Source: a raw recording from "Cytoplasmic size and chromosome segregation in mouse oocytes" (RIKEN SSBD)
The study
The authors artificially decrease or enlarge the cytoplasm of mouse oocytes, film them with controls, and ask whether cytoplasmic size affects the spindle, which forms without centrosomes, and chromosome segregation in meiosis.

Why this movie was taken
It is one recording of many, collected to compare oocytes with halved, doubled or control cytoplasm. Which of these this oocyte is was not recorded, nor was its stage at the first frame. Left: confocal fluorescence, a maximum projection of 11 planes 4 µm apart, so depth is lost. Green (EGFP channel) is probably spindle microtubules and magenta (mCherry channel) probably chromosomes; both are inferred, as the archive names no markers. Right: transmitted light, middle plane only. 199 frames, about 5.02 min apart, 0 to 994.9 min; 0.119 µm per pixel in the source data, field 53 µm. 17 frames are missing and black. Jumps of the whole field are probably the microscope re-centring. Images are smoothed, gamma 0.8, with fixed contrast per channel for this movie alone; bleaching is uncorrected. The recording was not chosen for what it shows and may be uneventful.

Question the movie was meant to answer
How do the green and magenta signals change in arrangement, shape and position over time in this oocyte, and, across the collection, does this depend on cytoplasmic size?

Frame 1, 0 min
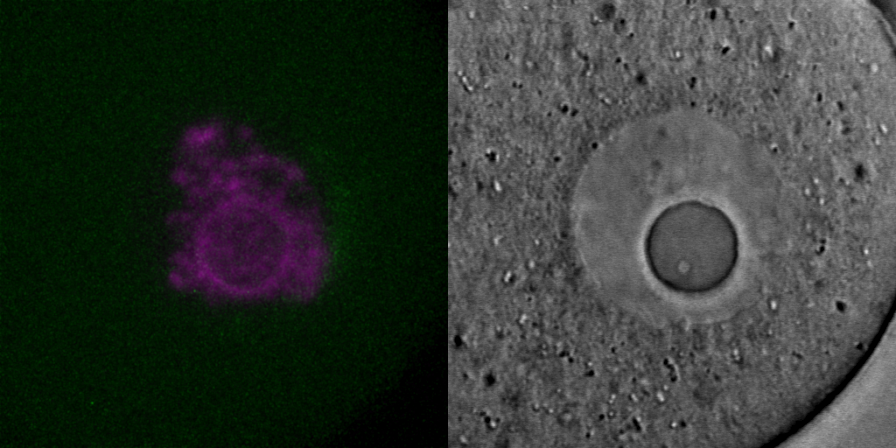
This is a fully grown mouse oocyte still in prophase I arrest, because its nucleus, the germinal vesicle, is intact: a smooth, organelle-poor sphere about 25 µm across in granular cytoplasm, holding one dense nucleolus of about 11 µm. The chromatin (inferred mCherry marker) rims the nucleolus and spreads around it in clumps and strands. A nucleolar rim resembles the "surrounded nucleolus" state, which in other work marks oocytes competent to mature, though projection flattens the arrangement. The probable microtubule signal is a faint cytoplasmic haze, slightly stronger beside the nucleus on the side facing the nearer cell edge, perhaps an early microtubule-organising centre; no spindle exists.

Normally, when cAMP-dependent inhibition falls, Cdk1 activation breaks down the envelope and condenses the bivalents. Mouse oocytes lack centrioles, so many acentriolar organising centres and chromatin-driven nucleation build a microtubule mass that slowly becomes bipolar. Actin then carries the spindle to the cortex, and homologues separate as a small polar body is extruded.

The experiment asks whether cytoplasmic volume, which sets the supply of spindle components and dilutes nuclear factors, changes spindle assembly and segregation fidelity. Only part of this cell is in view, so its size class cannot be judged.

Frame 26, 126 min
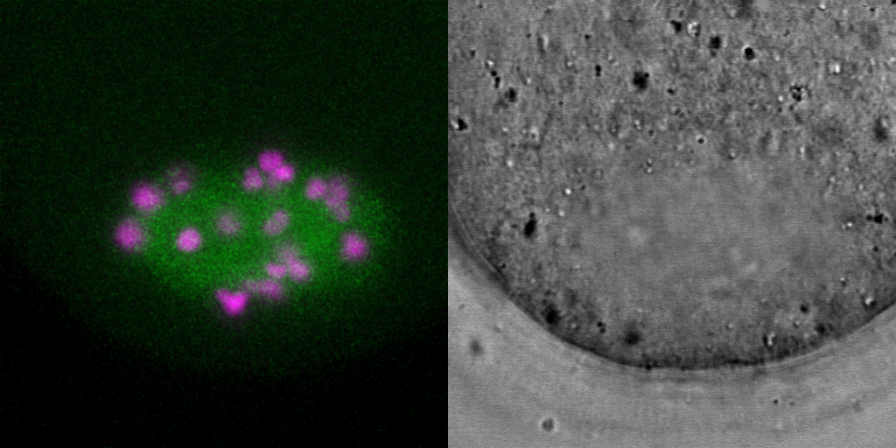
The oocyte has resumed meiosis and is in prometaphase I, with its chromosomes spread over a growing acentriolar microtubule mass. The nuclear envelope and nucleolus were gone by 20 min, when the chromatin had drawn into a dense clump with arms. By 40 min it was resolving into compact bodies, probably bivalents, while microtubule signal built up in patches beside and among them, fitting several organising centres plus nucleation near chromatin.

From 60 min the chromosomes moved apart as the mass grew between them. Most now lie along its margin; the few over its middle may sit on its upper or lower surface. In other mouse oocyte studies, microtubule growth and chromosome-arm motors drive such outward movement, before the chromosomes gather in an equatorial belt. None is evident here.

After 85 min the mass lengthened, reaching about 32 by 19 µm, roughly parallel to the nearby cortex. This suggests early bipolarisation, but no focused poles show. It displaces organelles, leaving a clear zone.

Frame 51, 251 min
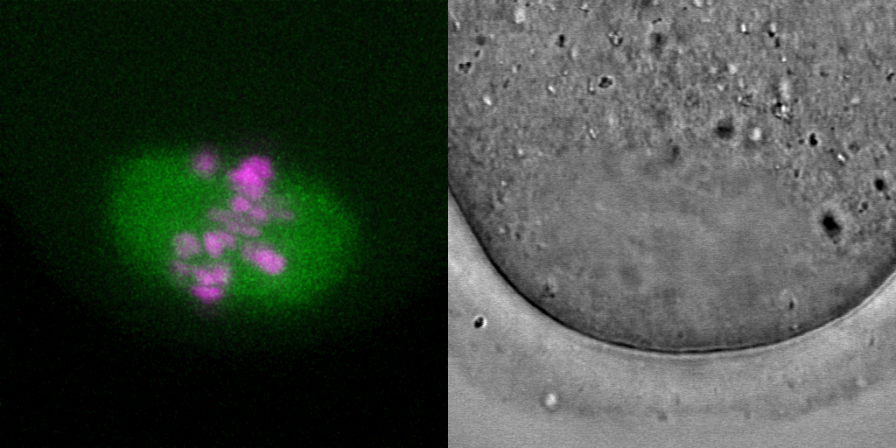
The oocyte is congressing its chromosomes on a spindle that is now bipolar in layout, so the earlier suggestion of early bipolarisation is supported. Until about 166 min the bivalents stayed scattered along the microtubule mass, which was then about 38 µm long. They began gathering by 191–211 min and then moved faster: their spread along the axis fell from about 28 µm to 14 µm by 251 min, leaving chromosome-poor microtubules on both sides. The belt is still loose, with stragglers, so this is late prometaphase.

From about 191 min several bivalents look stretched along the spindle axis, as expected if microtubules pull homologous kinetochores toward opposite poles; kinetochores are unlabelled, so biorientation is inferred. Chromosome-arm motors probably help push them inward.

The spindle shortened to roughly 30 µm, perhaps by pole compaction, though tilt in depth could contribute. Its ends remain broad, typical of acentriolar spindles. It still lies roughly parallel to the nearby cortex, without clear migration or homologue separation.

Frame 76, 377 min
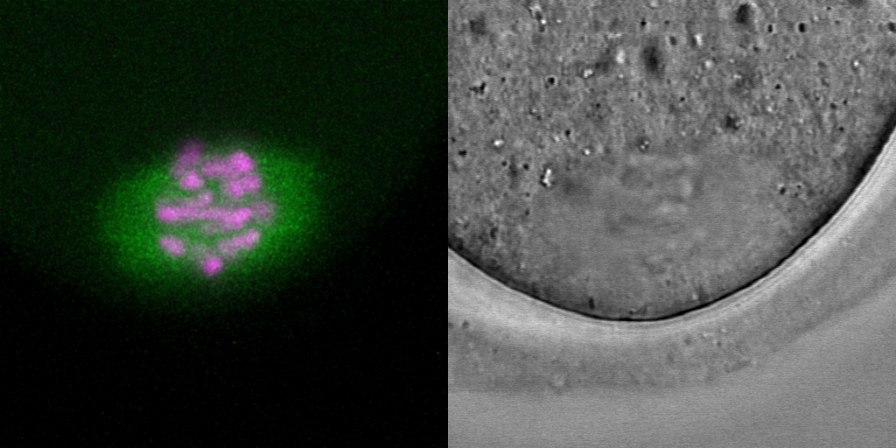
The oocyte has brought its chromosomes to a metaphase I-like belt, but the belt repeatedly tightens and loosens instead of settling into a thin plate. It spanned about 9–10 µm along the spindle at 271–281 min. Two bivalents lay outside it at 291 min, one near a pole and about 8 µm from the belt; by 301 min both were back. In other mouse oocyte work, incorrect kinetochore attachments are repeatedly released and remade at this stage, which would fit; attachments are not visible here.

At 312 min the chromosomes formed an open ring, probably a tilted belt, and at 322–332 min they drew into the tightest belt so far, about 7 µm. By 347 min it had widened again, and by 357–377 min the bivalents were elongated along the spindle axis and the belt was about 12–14 µm wide, suggesting opposing pulls resisted by cohesin-held chiasmata, plus staggering or tilt. The longest bar may be overlapping bivalents. No gap divides two sets, so anaphase has not begun.

The spindle shortened slightly, to about 27 µm. Its centre moved from roughly 15 to 12 µm from the cortex, perhaps early actin-driven migration, while staying roughly parallel to it.

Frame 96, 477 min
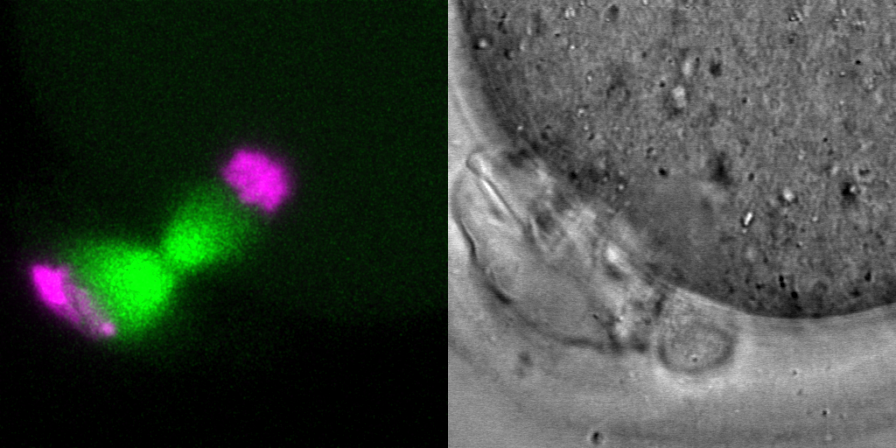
The oocyte has gone through anaphase I and is now in telophase, pinching off its first polar body. Its bivalents first drew into their tightest belt, about 7 µm along the spindle at 407–412 min, then spread to about 11 µm by 432 min. At 437 min the homologue sets were already parting, their centres about 8 µm apart, so separase, freed by APC/C activity, has probably cleaved arm cohesin. The spindle then still lay parallel to a smooth cortex.

By 442 min the sets stood about 20 µm apart, and the spindle had lengthened from 28 to 34 µm and swung by about 20°, so reorientation followed anaphase onset. The cortex now bulged on both sides of a notch, one bulge near each set. Activated mouse eggs do the same in meiosis II: a furrow forms between two protrusions over the chromatin sets, the spindle rotates, and one protrusion collapses (PMC8448345). Here the larger bulge became the polar body, whereas the other rounded into a chromatin-free body about 9 µm wide, whose detachment is unclear.

By 477 min the chromosome sets had compacted, about 26 µm apart, with no laggards visible between them. Microtubules had concentrated into a bright hourglass, fitting antiparallel bundles squeezed by a contractile ring into a midbody. Complete abscission is not shown.

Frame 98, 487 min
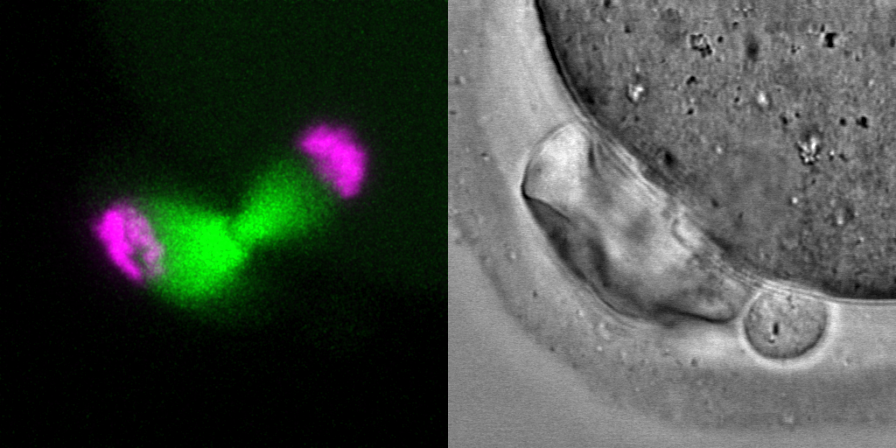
The oocyte is still in telophase I, its first polar body tethered by a microtubule bridge. The chromosome sets remain about 26 µm apart, so anaphase elongation has probably finished.

The bridge was already bent at the neck, by about 20° at 477 min, and the bend deepens slightly to about 30° by 487 min. The polar-body half has turned more than the oocyte half. A narrow bridge probably acts as a hinge, letting the polar body settle in the tight space under the zona, although tilt in depth may contribute. Microtubule signal still runs through the neck, so abscission is not evident.

The polar-body chromosomes now appear as an open ring, probably a plate seen more obliquely as that half turned. Both sets remain condensed, as expected without an interphase between the meiotic divisions. The polar body looks like a flattened lens beside a rounder oocyte surface, and the small chromatin-free body is rounder and more clearly outlined, though a focus change could sharpen both.

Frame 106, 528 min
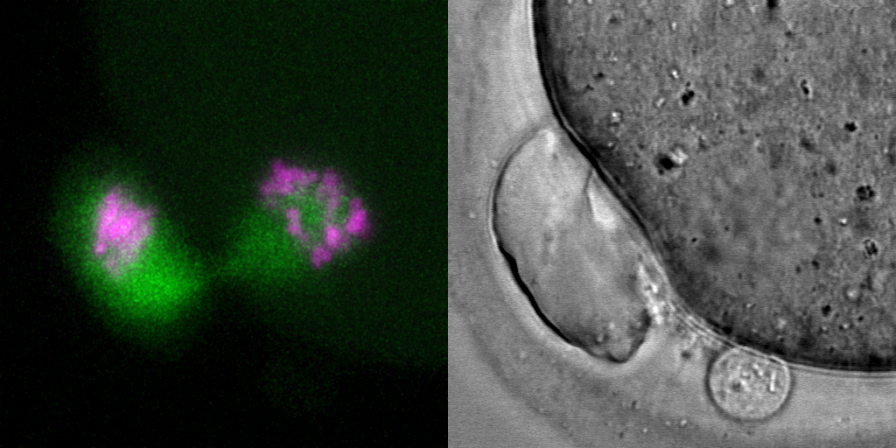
The oocyte is leaving telophase I and probably entering meiosis II, as the microtubules joining the two chromosome sets disappear. The bridge was still bright at 513 min, a thin faint strand by 523 min, and barely detectable at 528 min. The midbody microtubules have probably been disassembled or severed, which fits approaching abscission, but membrane closure cannot be seen.

The oocyte's microtubules dimmed too, most clearly after 513 min, while its compact chromosome plate opened from about 507 min into separate bodies in a loose ring about 12 µm wide. They stayed condensed, with no nucleus forming. In other mouse oocytes, Cdk1 activity rises again here and a new spindle assembles around the dyads; none is evident yet.

The polar-body chromosomes lost their crisp edge-on plate and now sit within diffuse microtubule-marker signal, perhaps from freed tubulin and rotation. The bend grew to about 50° and the sets moved slightly closer, to about 23 µm, as the polar body settled against the oocyte.

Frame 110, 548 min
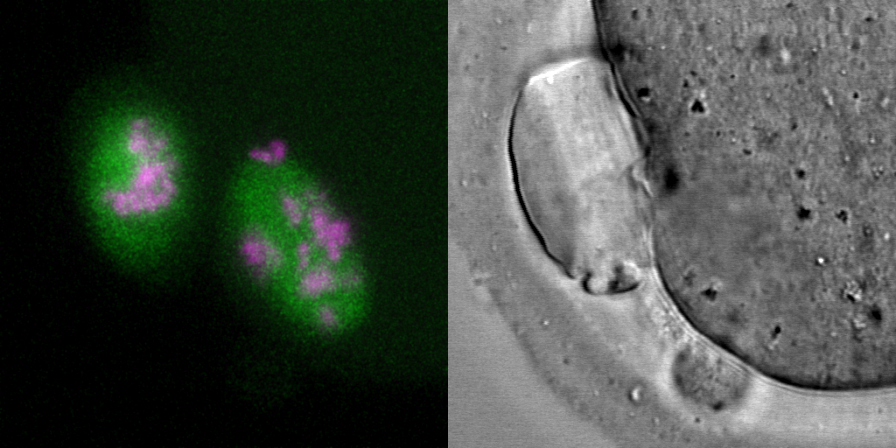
The oocyte has entered meiosis II and is building a new spindle around its dyads. At 528–533 min the chromosomes still ringed a weak patch of microtubule signal beside the fading remnant of the first spindle. By 543 min a brighter oval mass filled and extended beyond the ring, and by 548 min it was about 24 by 13 µm. Growth this fast suggests renewed nucleation near chromatin and from acentriolar organising centres, perhaps reusing tubulin from the old spindle, as Cdk1 activity rises again.

The dyads spread along the mass as it lengthened, with a small group left at one end, so this is prometaphase-like, without an equatorial belt. The mass lies just under the cortex, roughly parallel to it, and excludes organelles there.

The microtubule bridge is undetectable by 543 min, supporting its severing or disassembly. In the polar body, the concentrated microtubule signal near the neck has become a haze around irregular, still condensed chromatin, with no clear spindle. Small blebs form at one end of the polar body.

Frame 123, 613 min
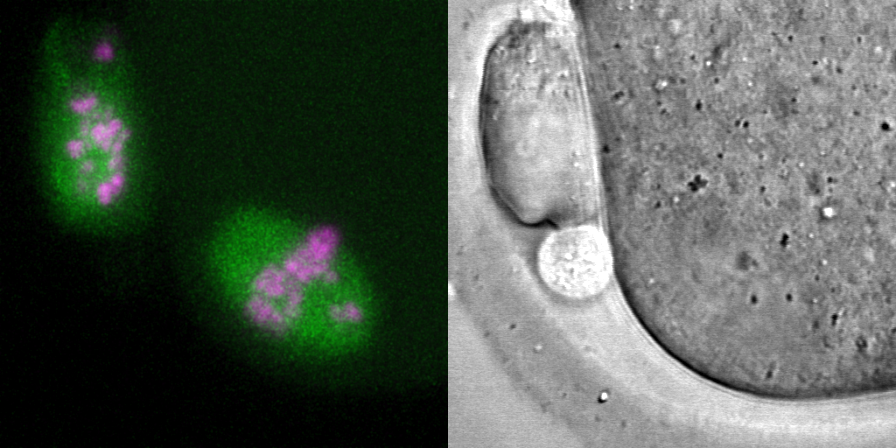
The oocyte has congressed its dyads into a metaphase II-like belt, but alignment is not yet stable. They were still scattered over the new spindle at 568 min; by 583 min most had gathered near its middle, leaving chromosome-poor microtubules on both sides. This bipolar layout arose about 40 min after the mass became clear, much faster than in meiosis I. A persistent outlier at one end was gone by 603 min, probably having joined the belt, but at 613 min another body lies about 7 µm out in the opposite half. Incorrect attachment of sister kinetochores, followed by correction, could explain this. The spindle remains about 23 µm long and roughly parallel to the cortex, with no segregation.

In the polar body, the condensed chromosomes have spread into separate bodies, while microtubule-marker signal fills much of the cell, suggesting dispersed tubulin rather than an organised spindle. The polar-body chromosomes and oocyte spindle are now about 29 µm apart, consistent with loss of their bridge; the end blebs have disappeared.

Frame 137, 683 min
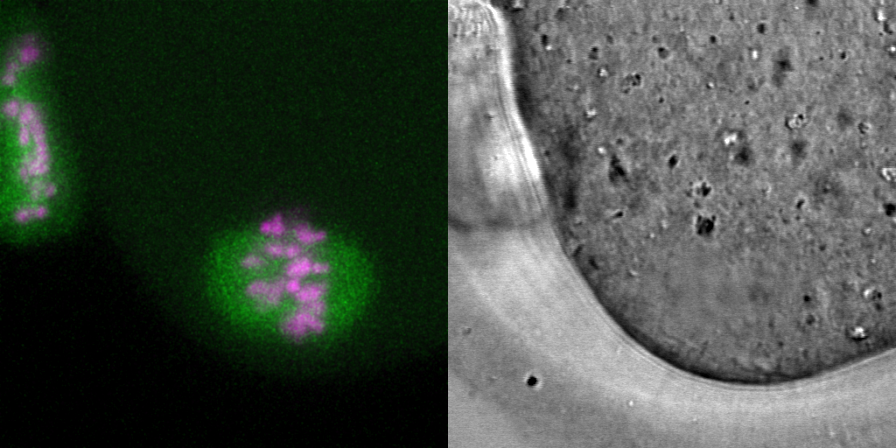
The oocyte is holding its dyads at a metaphase II-like equator, with repeated small departures and no sister separation. The outlier seen at 613 min had joined the belt by 623 min. Another body lay outside it at 648 min and was gone by 658 min, strengthening the idea of continuing attachment correction. By 683 min the belt had loosened from about 6 to 9 µm wide, while the spindle looked rounder and slightly shorter, roughly 20 µm, so tilt in depth probably contributes. The oocyte may be entering metaphase II arrest, which in mouse eggs is maintained by Emi2 blocking APC/C, but an hour is too short to establish that.

The chromatin-free body left the focal plane by 623 min, and a blurred bright patch appeared between polar body and oocyte. It probably slid into that gap, suggesting it is detached or only loosely tethered.

The polar body's still condensed chromosomes strung out along its long axis, over about 21 µm, without an evident bipolar spindle.

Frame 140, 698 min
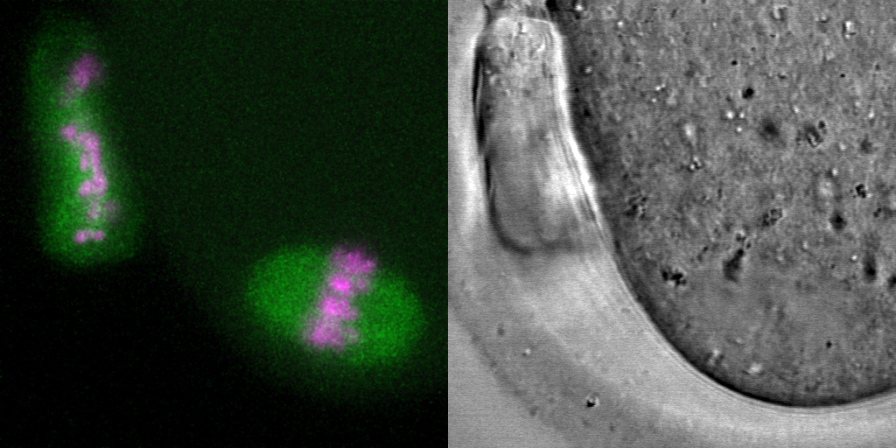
The oocyte's dyads now form the tightest metaphase II belt for some time, recovering from the loosening at 683 min without any sister separation. At 688 min they were still staggered, but by 693 min they had drawn into a narrower band, and by 698 min they formed a compact plate about 5–7 µm thick, with clear microtubule-filled halves on both sides and no outliers.

Much of this may be rotation rather than congression: the spindle lengthened from about 20 to 22 µm as the plate narrowed, and a tilt in depth of about 25° at 683 min could account for both. So the earlier loosening was probably partly a viewing effect, although correction of sister-kinetochore attachments may also contribute. The spindle axis also turned about 10° in the plane, remaining roughly parallel to the curved cortex.

The polar body's condensed chromosomes stay strung out over about 21 µm in a diffuse microtubule-marker haze, still without an evident bipolar spindle.

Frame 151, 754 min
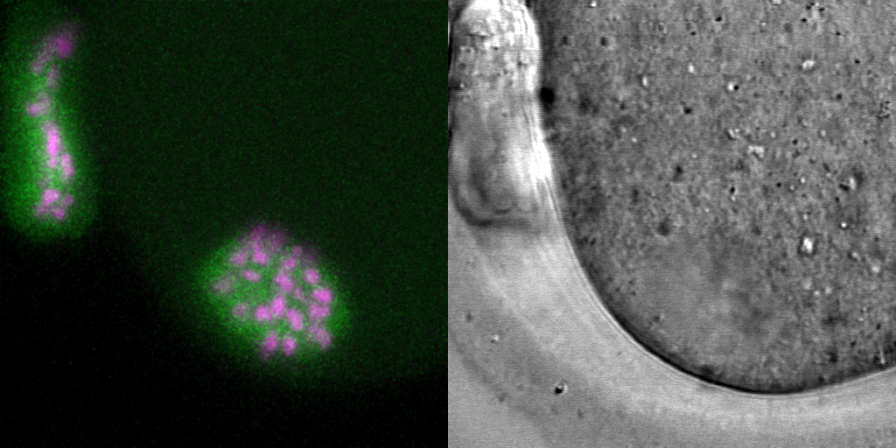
The oocyte still appears to be in metaphase II. Its spindle is probably turning so that one pole points more toward the viewer, exposing the plate's face. The edge-on plate opened abruptly by 708 min into a band about 10 µm wide, stayed 8–10 µm wide through 734 min, then spread into an oval disc about 16 by 12 µm by 754 min. The microtubule outline meanwhile shortened from about 21 to 18 µm, as foreshortening predicts. Seen from the side, the plate was 13 to 16 µm long, so the exposed disc need be no larger than the plate, and loosening from the equator need not be invoked. Roughly 20 bodies can be distinguished, fitting 20 unseparated dyads, although overlap limits the count; no two sets are parting.

A dark inclusion, probably the same one, moved about 9 µm along the cortex away from the spindle from 719 to 754 min. Actin-driven streaming does this in other metaphase II oocytes, but one particle is weak evidence.

The polar-body chromosomes remain condensed and strung out.

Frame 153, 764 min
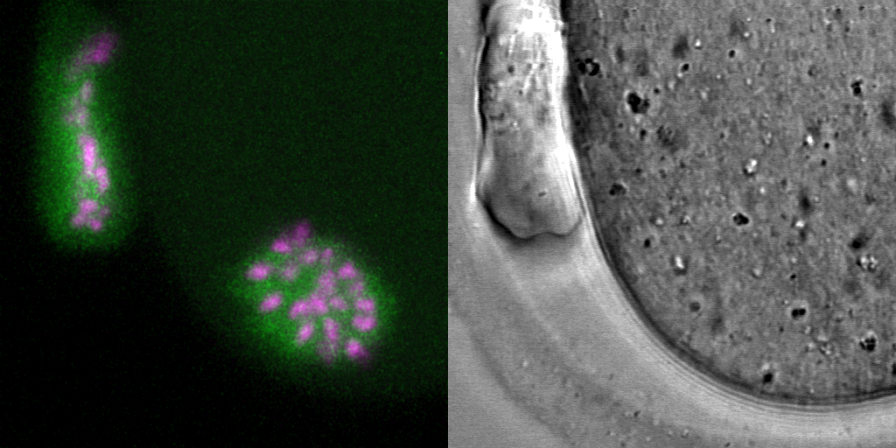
The oocyte still holds its dyads within the metaphase II spindle, which is still turning its plate toward the viewer. At 759 min the dyads filled an oval about 16 by 13 µm. By 764 min the oval was about 17 by 12 µm, with a denser central cluster and several bodies near the spindle margin. The area they cover rose only about 8% from 754 to 759 min and then held, and a plate already up to 16 µm long when seen side-on could show this much by tilting. Their pattern changed between neighbouring frames, so some dyads may be shifting, perhaps through correction of sister-kinetochore attachments, but loss from the equator is not shown; with the poles indistinct, axial positions cannot be read. About 20 bodies are still distinguishable, and no two groups are parting, so anaphase II has not begun.

The organelle-poor zone vanished at 764 min, but the microtubule signal persisted; a focus shift, which also sharpened the polar body's edge, explains this better than spindle loss. The polar-body chromosomes remain condensed and strung out.

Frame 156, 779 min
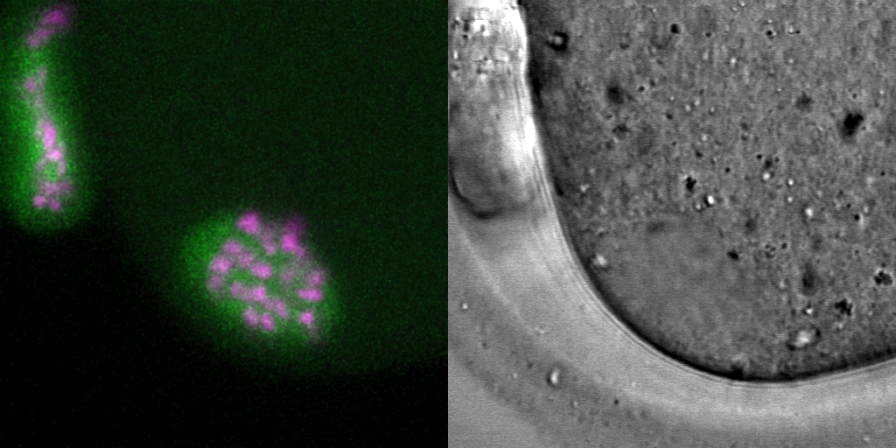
The oocyte remains in metaphase II, and its dyads have drawn back slightly instead of scattering further. The oval they cover shrank by about 15% in area from 764 to 769 min, then settled at about 16 by 12–13 µm from 774 min, close to the disc at 754 min; the dyads are more evenly spaced, without the dense central cluster. Continuing adjustment of sister-kinetochore attachments could do this, but a change this small more simply comes from tilt. About 20 bodies remain distinguishable and no two sets are parting.

The spindle is probably still wobbling with its axis tilted in depth. Microtubules extended past the dyads on two opposite sides at 769 min, but by 779 min mainly on the side toward the polar body, as if a pole leaned that way.

The organelle-poor zone around the spindle is clear again by 774–779 min, supporting a focus shift at 764 min. The polar body and spindle moved together across the field, so neither migrated relative to the other. The polar-body chromosomes remain condensed and strung out.

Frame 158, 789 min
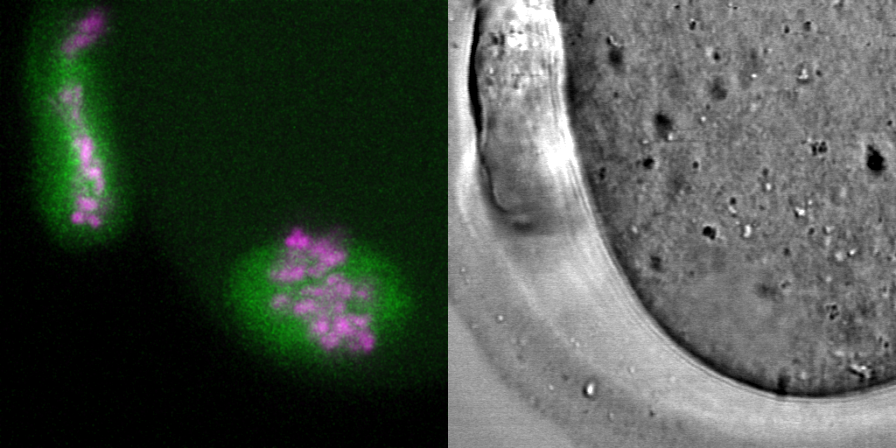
The oocyte is still in metaphase II, and its spindle is probably turning back so that its axis lies nearer the viewing plane. The oval disc of dyads becomes a slanted band by 784 min, and by 789 min the band is about 17 µm long and 11 µm wide, down from about 13 µm at 779 min. Microtubules now extend beyond it on both sides instead of mainly toward the polar body, and the spindle outline lengthens slightly, from about 20 to 21 µm.

Shortening of the chromosome pattern along one direction while the spindle lengthens is what turning predicts. It indicates that most dyads stayed near the equator, so tilt explains the earlier spread better than dispersal does. The spindle is about as long as at 698 min, yet the belt is wider than the 5–7 µm plate seen then, so some loosening or remaining tilt is likely. No two sets are parting, consistent with sister cohesion holding.

The polar-body chromosomes remain condensed and strung out.

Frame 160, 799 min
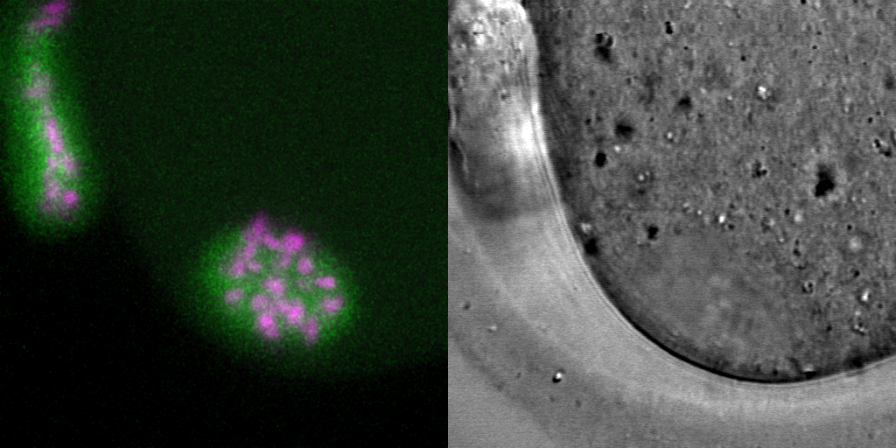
The oocyte remains in metaphase II, and its spindle is probably swinging back toward a pole-on view, so the turn at 789 min was one swing of a wobble. The dyad band opens from about 11 µm wide into an evenly spaced oval about 16 by 12 µm by 799 min, while the spindle outline shortens from about 21 to 19 µm. Microtubules again extend past the dyads mainly toward the polar body. The disc resembles those at 754 and 779 min, and about 20 bodies remain distinguishable, so the dyads are not scattering progressively and sister cohesion appears to hold.

A large dark inclusion deeper in the oocyte drifted roughly 5 µm toward the spindle side over both intervals, relative to the zona, while the spindle stayed nearly in place. Inward return flow of actin-driven streaming would do this in other eggs, but rolling of the oocyte could too.

The polar-body chromosomes remain condensed and strung out.

